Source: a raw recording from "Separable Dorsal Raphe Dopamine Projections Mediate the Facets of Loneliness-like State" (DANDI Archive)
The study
The authors ask how dopamine input from the dorsal raphe to the amygdala, and 24 h of social isolation, affect how central amygdala neurons represent social and non-social stimuli. Freely moving DAT-Cre mice explored a three-chamber arena for 5 min, then for 10 min with an unfamiliar juvenile mouse under one cup and a new object under another.

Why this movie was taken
It is one of many sessions, comparing group-housed mice with or without red light, and isolated mice; dopamine neurons express ChrimsonR or tdTomato (control). This is male C392 (subordinate rank), group-housed, ChrimsonR, light off. Central amygdala neurons express GCaMP7f (brighter when active), imaged by one-photon miniature microscope through a GRIN lens. Left: spatially filtered fluorescence. Right: change above each pixel's 25th percentile in this clip. An outer ring is the lens rim, which can flicker with motion; dark halos round active cells come from the filter. The movie was already motion-corrected. Clip: 0-59.7 s, 200 frames, about 0.3 s apart (6 raw frames averaged), starting 7.3 min into a 16 min recording, by protocol with juvenile and object present. Approach times and scale are not given. The excerpt was not chosen for its content and may be uneventful.

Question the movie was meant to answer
Which central amygdala neurons change activity, and when, while a group-housed mouse without stimulation can explore a juvenile and an object?

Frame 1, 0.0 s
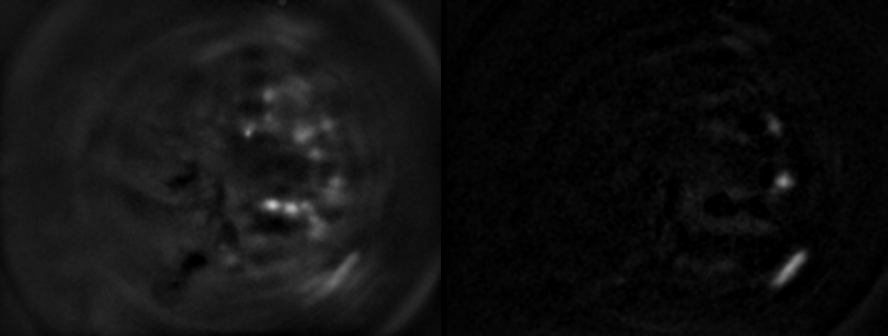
The central amygdala is a mostly GABAergic nucleus whose neurons inhibit one another and project to brainstem, hypothalamus and extended amygdala, helping to turn salient events into arousal, approach or avoidance. In slices of its lateral part, about 29% of tested pairs were connected, nearly all in one direction only, and one neuron's input could halt another's firing [PMC5364643]. When these neurons fire, calcium enters and GCaMP7f brightens, then fades over a fraction of a second to a few seconds depending on how long the cell fired and how fast it clears calcium, so each flash reports a burst rather than single spikes. Dopamine fibres from the dorsal raphe reach this network and can also release glutamate there [PMC4752823]. With the light off ChrimsonR is not driven, leaving only the mouse's own release, and the session tests which cells respond while a juvenile and an object are available.

At this moment activity is sparse. GCaMP-bright neurons cluster in one half of the lens field, beside dark branching gaps that are probably blood vessels, yet only three sources stand clearly above their own baseline: a compact round soma on the outer flank, a weaker one above it, and an elongated source near the rim, probably a neuron stretched by off-axis lens aberration. The row of brightest cells shows no rise over baseline, so its brightness reflects high resting calcium, steady firing or strong expression rather than a new burst. The active cells were already up when the clip began, so their onset, and what the mouse was doing, are unknown.

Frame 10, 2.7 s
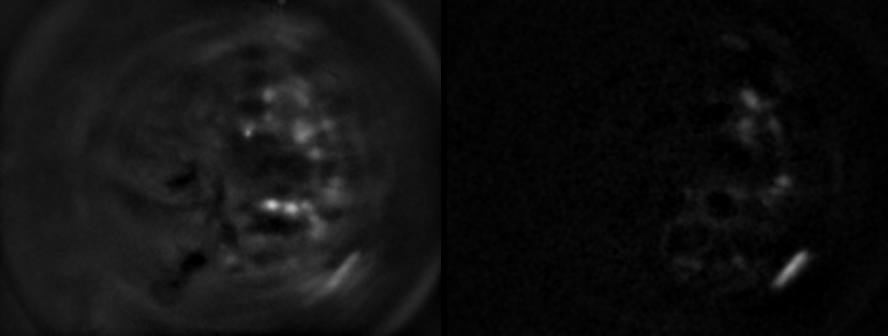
Activity is passing from one small set of central amygdala neurons to another. The compact flank soma dims steadily to about half over 2.7 s and the weaker cell above it also fades. This is slower than GCaMP7f's own decay after a brief stimulus, so firing may be tapering rather than stopped, but calcium that built up over a long burst, or was buffered by abundant indicator, could also clear this slowly. From about 1.8 to 2.1 s, two or three neighbouring sources in the upper cluster brighten, clearest by 2.7 s, which suggests they began firing close together. Shared excitatory input or release from local inhibition could explain this, but out-of-focus light could make one cell look like several, and the mouse's behaviour is unknown.

The elongated rim source barely changes, which fits sustained firing, although a slow focus shift at the lens edge could also hold it bright. The brightest row stays dark in the change signal, with a faint surround where its filter halo has weakened; these cells are probably in a relatively quiet phase.

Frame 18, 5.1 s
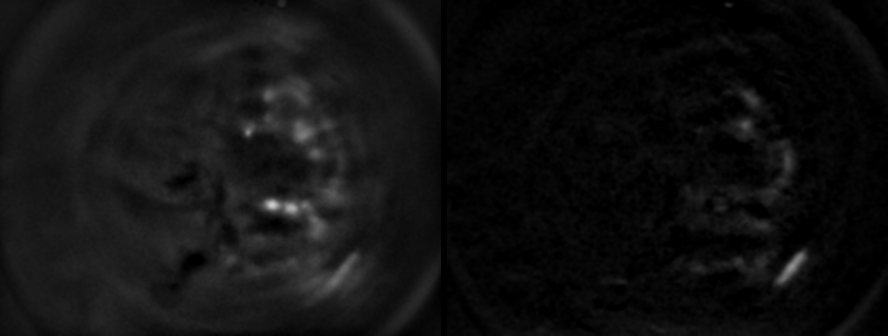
The small group of upper-cluster neurons that had just become active is quieting again, and no new ensemble clearly replaces it. The upper source peaks at 3.3 s and then falls to about half by 5.1 s. The lower one weakens sooner but brightens again at 4.8 to 5.1 s as a sharper spot. That difference suggests at least two cells with separate firing, though a shared input that wanes unevenly would look similar. The compact flank soma keeps fading slowly.

The changes at 4.8 to 5.1 s are hard to assign. A thin arc appears along the cluster's outer edge and the brightest row gains a mottled outline while faint edges rise across the field and lens rim, as expected if the brain moved slightly under the lens. The in-plane shift is small, however, and too slight to account for the arc, so a focus change or real firing there remains possible. The mouse may have moved its head, but behaviour is not shown. The row gives no clear evidence of a burst yet, and the elongated rim source remains elevated throughout, though it has begun to dim.

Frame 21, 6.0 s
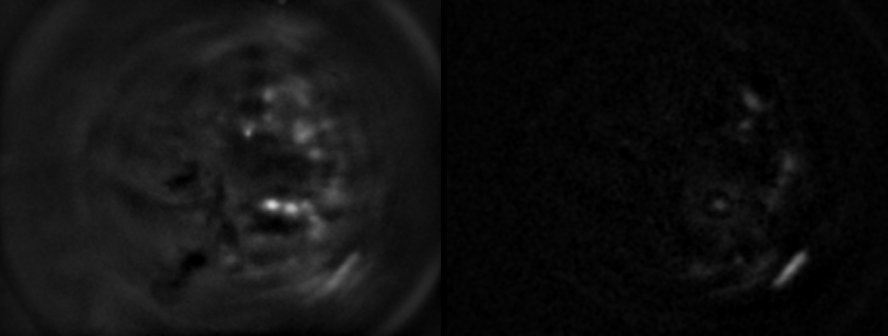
One neuron in the brightest row now shows a modest calcium rise of its own, the first credible sign of firing there. The field-wide edges largely clear by 5.7 s, yet a compact spot over the inner cell, at one end of the row, grows from 5.1 to 5.7 s and holds its position through 6.0 s, ringed by the filter's dark halo. The small in-plane shift would change this cell's brightness far less than the rise observed, so weak firing is probable, though a focus change could still brighten such a bright cell. Its row neighbours show no matching rise, which argues against a shared burst.

The upper-cluster neurons keep quieting, the lower source most clearly. The arc along the cluster's outer edge also outlasts the movement, as a softer patch that dims slowly, so it probably includes a weakly active or out-of-focus neuron. The rim source is still raised but dimming. Without behavioural timing, none of this can be assigned to the juvenile or the object.

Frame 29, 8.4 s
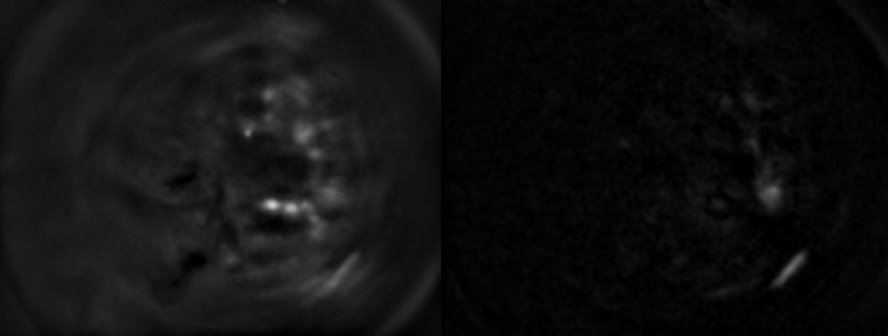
A neuron, or a tight group of them, on the outer flank of the cluster has begun to fire strongly just beyond one end of the brightest row. It lies close to the compact soma that was active when the clip began, but nearer the row, so it is probably a neighbour. GCaMP signal there is weak at first, gathers into a small spot by 7.2 to 7.5 s, then climbs steeply by 8.1 s and holds through 8.4 s, a rise quick enough to fit a burst. Faint tissue edges across the field from 6.3 to 7.5 s suggest another brain shift, but they have cleared by 8.1 s while this source is bright, so movement alone is unlikely to explain it. Its broad, soft outline with a tail toward the upper cluster suggests out-of-focus cells or several neighbours.

The row cell and the patch farther along the outer edge fade meanwhile, so activity moves between cells rather than spreading. Mutual inhibition could contribute, but so could separate inputs. The rim source has dimmed by about a third from its early peak, consistent with slowly declining calcium.

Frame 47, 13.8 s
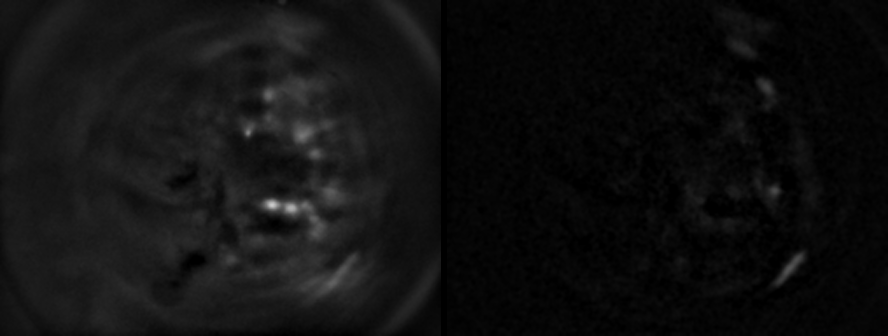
Central amygdala activity is again moving between cells, this time along the outer side of the cluster. The flank source that had just burst declines from 9 s but brightens again at about 11.1 s before the movement-free fall resumes, which suggests a second, weaker run of spikes. Its broad haze fades first and leaves a compact spot still raised at 13.8 s. That separation supports at least two contributors: probably one focused soma that fires repeatedly, plus neighbours or out-of-focus cells that fell quiet.

As the flank weakens, an elongated source beside the upper cluster appears from 10.5 to 11.1 s, is strongest around 12.0 to 12.9 s and is dimming by 13.8 s. Its build-up over about two seconds fits a run of spikes rather than one brief burst. A softer source beyond it follows from 12.9 s, though its blur near the lens edge makes a focus shift possible. The order could reflect staggered inputs or disinhibition; it does not show activity spreading cell to cell.

The brightest row sinks back toward baseline, consistent with reduced firing, while the rim source keeps dimming slowly.

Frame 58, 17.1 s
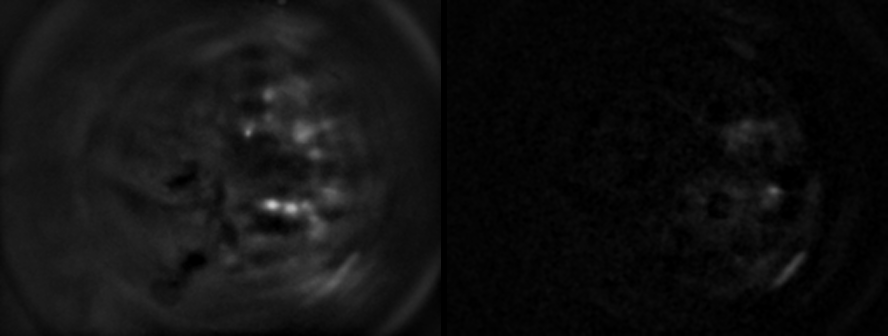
Activity is returning to the upper cluster while the outer-side neurons quiet. The elongated source beside that cluster falls to about a quarter of its peak by about 15.9 s, and the softer one beyond it fades too. From about 14 s, and more strongly from 15.6 s, a diffuse GCaMP rise builds within the upper cluster, and by 17.1 s it has widened toward the outer side. A gradual, broad rise without a sharp soma probably reflects several neurons or their processes, some out of focus, receiving overlapping excitation or released from inhibition. Because faint arcs appear near the rim at 17.1 s, movement may contribute to the last widening, but not readily to the steady build-up before it.

The compact flank soma never returns to baseline and regains some brightness by 16.5 to 17.1 s, as expected if it resumed stronger firing. In the brightest row, the low signal shrinks to one end, so its cells are not changing together; any recovery is weak. The rim source continues its slow, steady fall and is now below half of its early peak. So smooth a decline fits slowly easing activity or a gradual focus change at the lens edge, not constant firing. None of this shows what the mouse was exploring.

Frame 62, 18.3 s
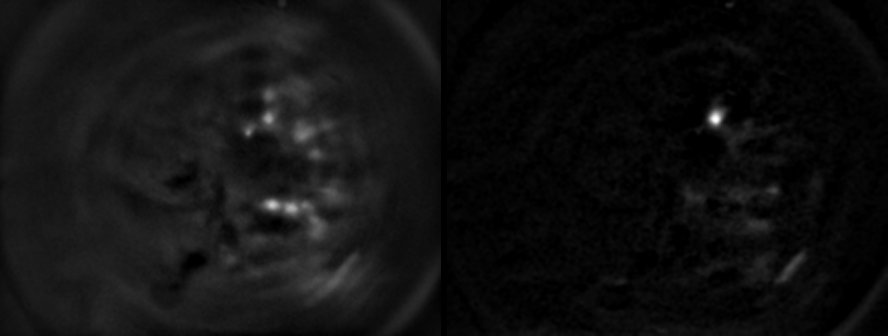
One neuron at the inner edge of the upper cluster has started a strong burst, the sharpest single-cell event so far. GCaMP signal in its soma is barely raised at 17.4 s, clear by 17.7 s and still climbing at 18.3 s. GCaMP7f would rise faster than this after a single spike, so calcium is probably accumulating over a train of spikes. The soma brightens in place and begins before the field-wide tissue edges of 18.0 to 18.3 s, so movement is unlikely to be the cause. A small extension on one side may be a proximal dendrite or a neighbour.

The diffuse activity beside it weakens as this cell rises. Inhibition among these largely GABAergic neurons could produce that contrast, but so could separate inputs, and the filter's dark halo may exaggerate the loss nearby. The flank soma dims again, so its recovery was brief. Weak patches around the brightest row appear with the tissue edges and are not convincing firing. The rim source keeps fading smoothly and shows no new rise.

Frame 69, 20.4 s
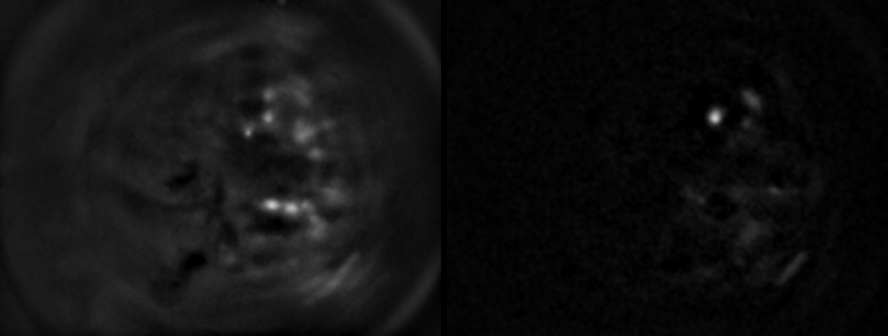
The bursting neuron at the inner edge of the upper cluster has passed its peak, and its calcium winds down as other sources across the cluster start to fire. Its soma is brightest around 18.6 to 18.9 s, then falls to about 60% by 20.4 s. The fall is smooth, with a half-time near 2.3 s, much like the fall of the neurons that were active earlier. Slow calcium clearance after a strong spike train could therefore explain it as well as firing that continues at a falling rate.

The neighbouring diffuse activity fades further and does not rebound as this cell weakens, giving little support to simple inhibition between them. Instead, a small spot emerges on the cluster's outer side by 19.8 s, and a larger elongated source above it appears at 20.1 s and strengthens by 20.4 s. The elongated source sits exactly where the upper cluster's stronger source fired at 2.1 to 3.3 s, so it is probably the same neuron bursting again. Without field-wide tissue edges then, new firing is likely.

A soft patch below the brightest row outlasts the earlier movement and has grown since, so weak or out-of-focus firing there is plausible. The flank soma stays weakly raised, and the rim source has dimmed to about a third of its early peak.

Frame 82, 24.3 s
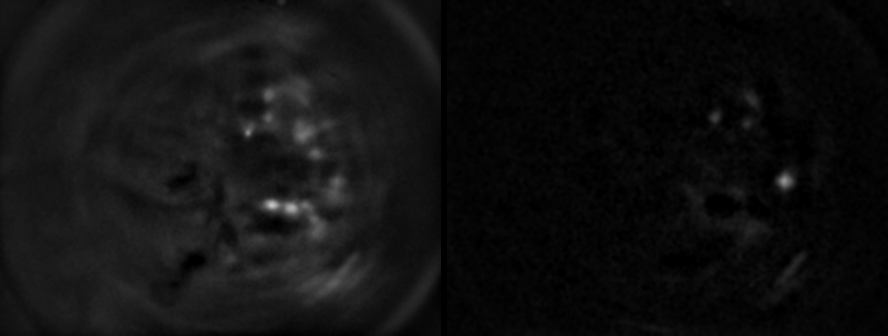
A neuron on the outer flank has begun a second burst while the upper-cluster cells wind down. Its compact soma is not evident at 23.1 s, clear at 23.7 s and brighter still at 24.3 s, so calcium is probably building over a run of spikes. Few tissue edges accompany it, which favours firing over movement. It coincides in position and size with the compact soma that was already active when the clip began, so one cell has probably returned after roughly 20 s of quiet. It lies slightly farther out than the weak flank spot, which had faded by 23.1 s and is a neighbour.

The earlier bursting soma dims over about 4 s but is still slightly raised, as calcium is cleared or firing tapers. The elongated source above the small spot also fades, while the small spot changes little.

The brightest row stays at baseline while the soft patch below it persists and slowly dims. The row hardly changed as the patch grew and faded, so a weakened filter halo does not explain it well; weak or out-of-focus firing remains plausible. The rim source briefly broadens at 23.1 s, probably from a shift, then dims.

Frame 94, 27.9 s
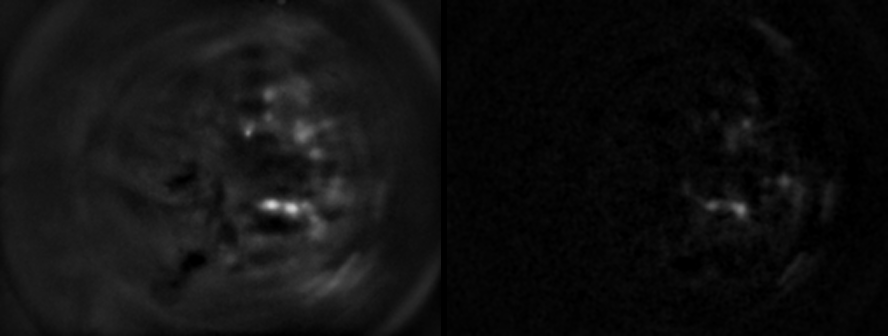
Neurons in the brightest row are becoming active as the flank neuron's burst ends. The flank soma stays near its peak until 24.9 s, then dims over about 3 s to less than half at 27.9 s, by calcium clearance, tapering firing or both. The row's inner end shows a faint brightening at 26.1 to 26.7 s, but it follows a small movement at 25.5 s and sits to one side of the soma, so it is weak evidence of firing. From 27.6 s, GCaMP signal rises at both ends of the row, the outer end faster, and by 27.9 s a fainter bridge joins them.

That last rise comes with arcs near the rim and a faint haze in the upper cluster, so a focus change may be adding light to these already bright cells. The in-plane shift is too small to produce it and the two ends rise at different rates, so firing is probable, though a coordinated burst is not established.

The soft patch below the row goes on fading gradually and does not drop as the row brightens, which again speaks against a filter halo from the row. The inner-edge soma that burst earlier is almost back to baseline. The rim source broadens and weakens, as movement would also produce.

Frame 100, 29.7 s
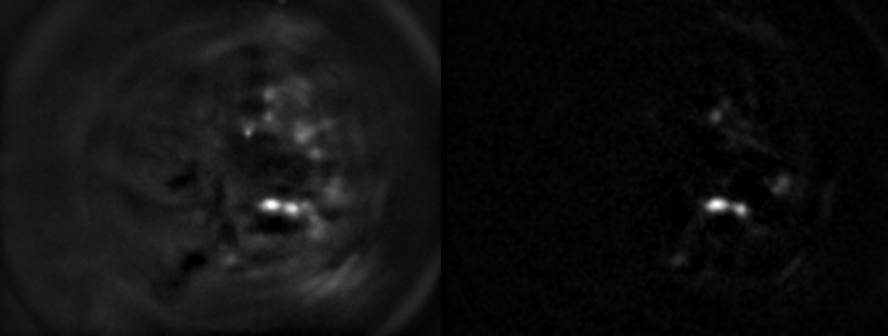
At least two neurons in the brightest row are now firing strongly, close together in time but not in lockstep. The outer cell leads until about 28.5 to 28.8 s and then dims slightly, while the inner cell keeps climbing, overtakes it by 29.1 s and is brightest at 29.7 s. The rim arcs weaken as the inner cell rises, and a focus shift would not readily make the two cells diverge, so the burst is real. The inner cell's steady climb suggests calcium accumulating over a spike train. Shared excitation reaching cells with different thresholds could explain the overlap, as could local disinhibition.

The diffuse upper-cluster haze peaks around 28.5 to 28.8 s and fades, while a compact soma on that cluster's inner side appears at 29.1 s, peaks at 29.4 s and is already dimming. It is the inner-edge neuron that burst at 17.4 s, now firing again about 12 s later and far more weakly. The flank signal gains a second lobe by 29.4 s, on the side of the flank neighbour that fired at about 8 s, so that cell is probably joining. A faint spot below the row, near the vessel-like gap, is too new to interpret.

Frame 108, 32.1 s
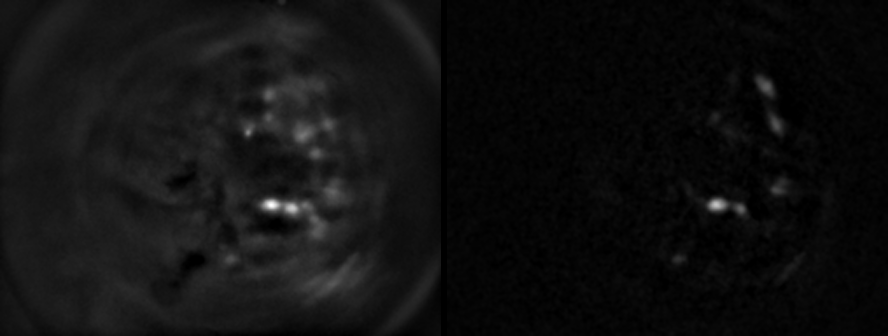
Two sources on the outer side of the upper cluster have joined the active set while the brightest row winds down. Both are near baseline at 30.0 s and clear by 30.6 s without strong field-wide tissue edges, so near-simultaneous firing is more likely than movement. Neither is new: the nearer one occupies the place of the weaker source raised at the start of the clip, and the one farther toward the rim fired at about 12 s. The nearer one is stronger at first and then dims, while the farther one gains strength and leads by 32.1 s. That divergence suggests two neurons with separate spike trains, perhaps sharing an onset input, rather than one stretched cell.

The row neurons part company. Between 30.0 and 32.1 s the outer cell loses nearly half of its calcium rise but the inner one only about a fifth. The inner cell is falling more slowly than it did after its weak event near 6 s, so it is probably still firing. The inner-side soma in the upper cluster falls nearly to baseline, and the flank pair weakens more slowly.

The spot near the vessel-like gap sharpens and holds its place until 31.2 s before fading, over a soma-like spot in the filtered image, so a weakly active neuron there is now plausible.

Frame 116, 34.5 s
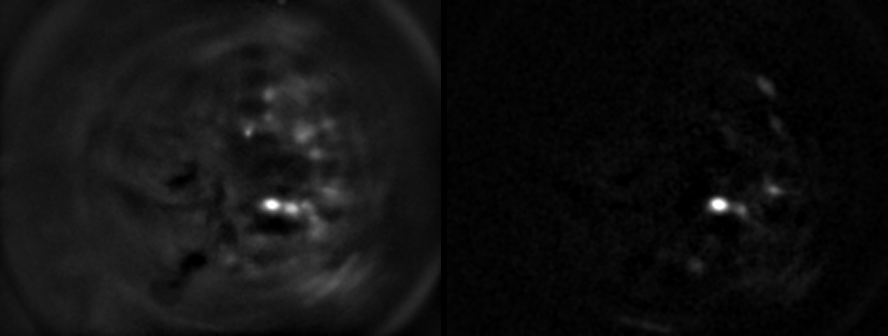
The inner neuron of the brightest row has begun a second, stronger burst, this time without its partner. Its GCaMP signal sags slightly until about 32.7 to 33.0 s, turns upward by 33.6 s and climbs steeply through 34.2 to 34.5 s, before calcium from the first burst has cleared, so new spikes are probably adding to what remains. The outer row cell stays at roughly half its earlier peak, with no matching rise. Rim streaks from 33.0 s suggest a small brain shift, but they precede the steep rise and fade while it continues, so firing is the better explanation. Input specific to this cell, or a difference in excitability, could separate the two neighbours despite their earlier overlap.

The two outer-side sources of the upper cluster fade gradually, the nearer one ahead of the other, as calcium clears or firing tapers. On the flank, the paired signal narrows to one compact spot that brightens from 33.0 s and by 34.5 s is nearly as strong as the flank burst of 8 to 9 s; it lies in the same place, so that neuron has probably fired again. The source near the vessel-like gap disappears by 33.0 s; a soft spot then appears closer to the row, displaced too far to be the same cell shifted, and may be another weakly active neuron.

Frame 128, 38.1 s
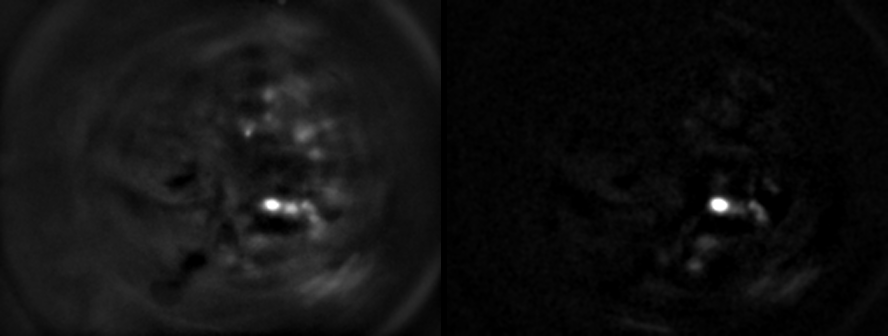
The inner neuron of the brightest row is in a prolonged active phase. Its GCaMP signal reaches near its highest level by about 35.1 s and holds there through 38.1 s, far longer than calcium from one brief burst should last, so it is probably still spiking. The display is near saturation, however, and may hide changes in rate. Its outer partner stays weak, so sustained drive or excitability specific to this cell remains the better explanation.

Just beyond that partner, a curved source appears by 35.1 s, weakens by 37.5 s and sharpens at 38.1 s. It may be two adjoining active neurons, but its shape and the tissue edges at 38.1 s leave room for a position shift.

The flank spot and both outer-side sources of the upper cluster fade gradually, as expected if their firing tapers. The soft spot below the row persists, and a second patch nearer the row emerges from 36.3 s. A weakened halo cannot easily explain it while the row is so bright, so weak or out-of-focus firing is plausible.

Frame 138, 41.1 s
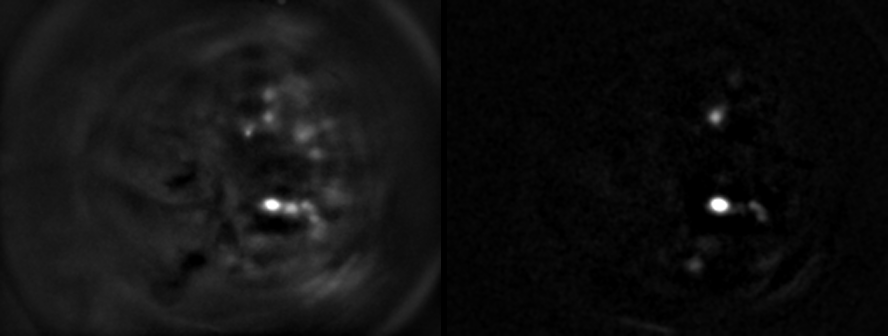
An upper-cluster neuron has begun to fire abruptly while the inner neuron of the brightest row stays active. The new burst's soma is at baseline at 40.5 s and clearly raised by 41.1 s, a rise quick enough for a burst. Field-wide tissue edges are weak by then and its neighbours stay dark, so movement is an unlikely cause. It is the inner-edge neuron that burst at 17.4 and 29.1 s, in the same place. The three onsets are each about 11.7 s apart, which could reflect slowly recurring input, an intrinsic rhythm or chance.

The inner row neuron has now held its high calcium for about 6 s, strengthening the case for continued spiking, though the saturated display still hides any change in rate. The two cells overlap, so activity in one does not silence the other.

The curved source beyond the row lengthens at 39.0 to 39.6 s alongside rim streaks, probably from a shift, but outlasts it in its original shape. Its sustained signal favours weak firing in one or two cells. Below the row, the nearer patch fades while the farther spot persists, suggesting separate sources.

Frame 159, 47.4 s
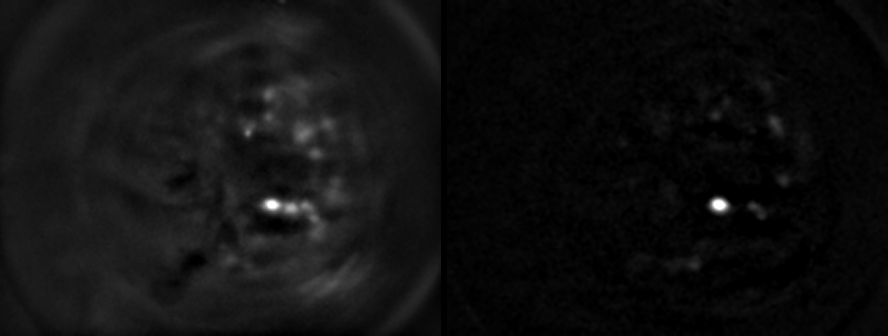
Three neurons on the upper and outer sides of the cluster fire in staggered bursts, and their calcium then falls together. The inner-edge upper-cluster soma peaks at 41.4 s and fades. A compact flank soma is absent at 42.0 s, rises from 42.3 s and peaks by 43.2 s, and an elongated source on the upper cluster's outer side follows from 43.8 s and peaks at 44.4 s. Tissue edges at 42.3 to 43.2 s accompany the flank rise, but it brightens in its own place and stays up after they clear, so a spike train is more likely than movement. Both cells are repeat participants: the flank soma was active at the start and at about 24 s, and the outer-side source at the start and at about 30 s. At 24 s the flank cell fired without this partner, so their grouping is not fixed. Their declines halve in roughly 2 to 3.5 s, like earlier bursts, which fits calcium clearance or tapering firing, and the staggered onsets argue against one synchronous input.

The inner row neuron is still strongly active after about 12 s, but its saturated core shrinks slowly, so its calcium is probably falling beneath the display limit and its firing easing. The curved source beyond the row and the two spots below it also weaken. Faint edges at 47.4 s smear the farther spot, so its shape then probably reflects a small shift.

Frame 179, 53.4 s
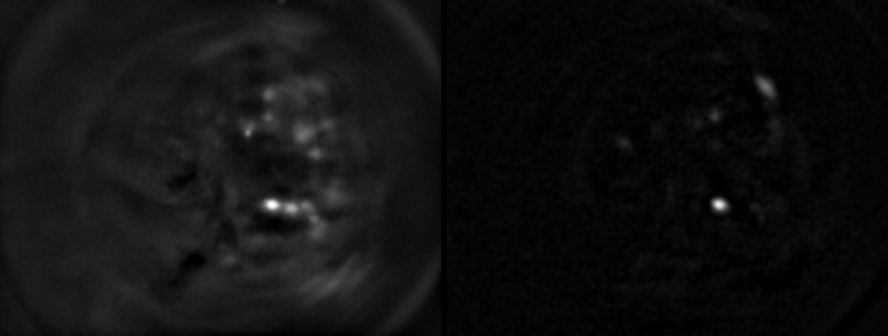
The inner neuron of the brightest row is winding down after almost 20 s of activity. Its calcium signal shrinks gradually and by 53.4 s is clearly dimmer, with little of its core still saturated. The fall is several times slower than the one that followed its own weak event near 6 s, so calcium clearance alone is a poor explanation and spiking probably continues at a declining rate, perhaps as its drive wanes. The curved source beyond the row and the spots below it fade nearly to baseline, as does the flank soma.

On the upper cluster's outer side, activity shifts to a neighbouring elongated source nearer the rim, the same one that fired at about 12 and 32 s. It begins to rise at 47.4 s as the nearer source remains visible, builds to 51.0 s, dips, and rises again from 52.8 s to 53.4 s; the overlap suggests two cells rather than one shifting, and the second rise suggests a fresh run of spikes. The inner-edge upper-cluster soma also fires again at 51.3 s, its fourth and a brief burst, 10.5 s after the last, so its recurrence is only roughly regular. A faint spot recurs in the sparse half of the field, possibly a weakly active neuron, but out-of-focus light or slight movement could also contribute.

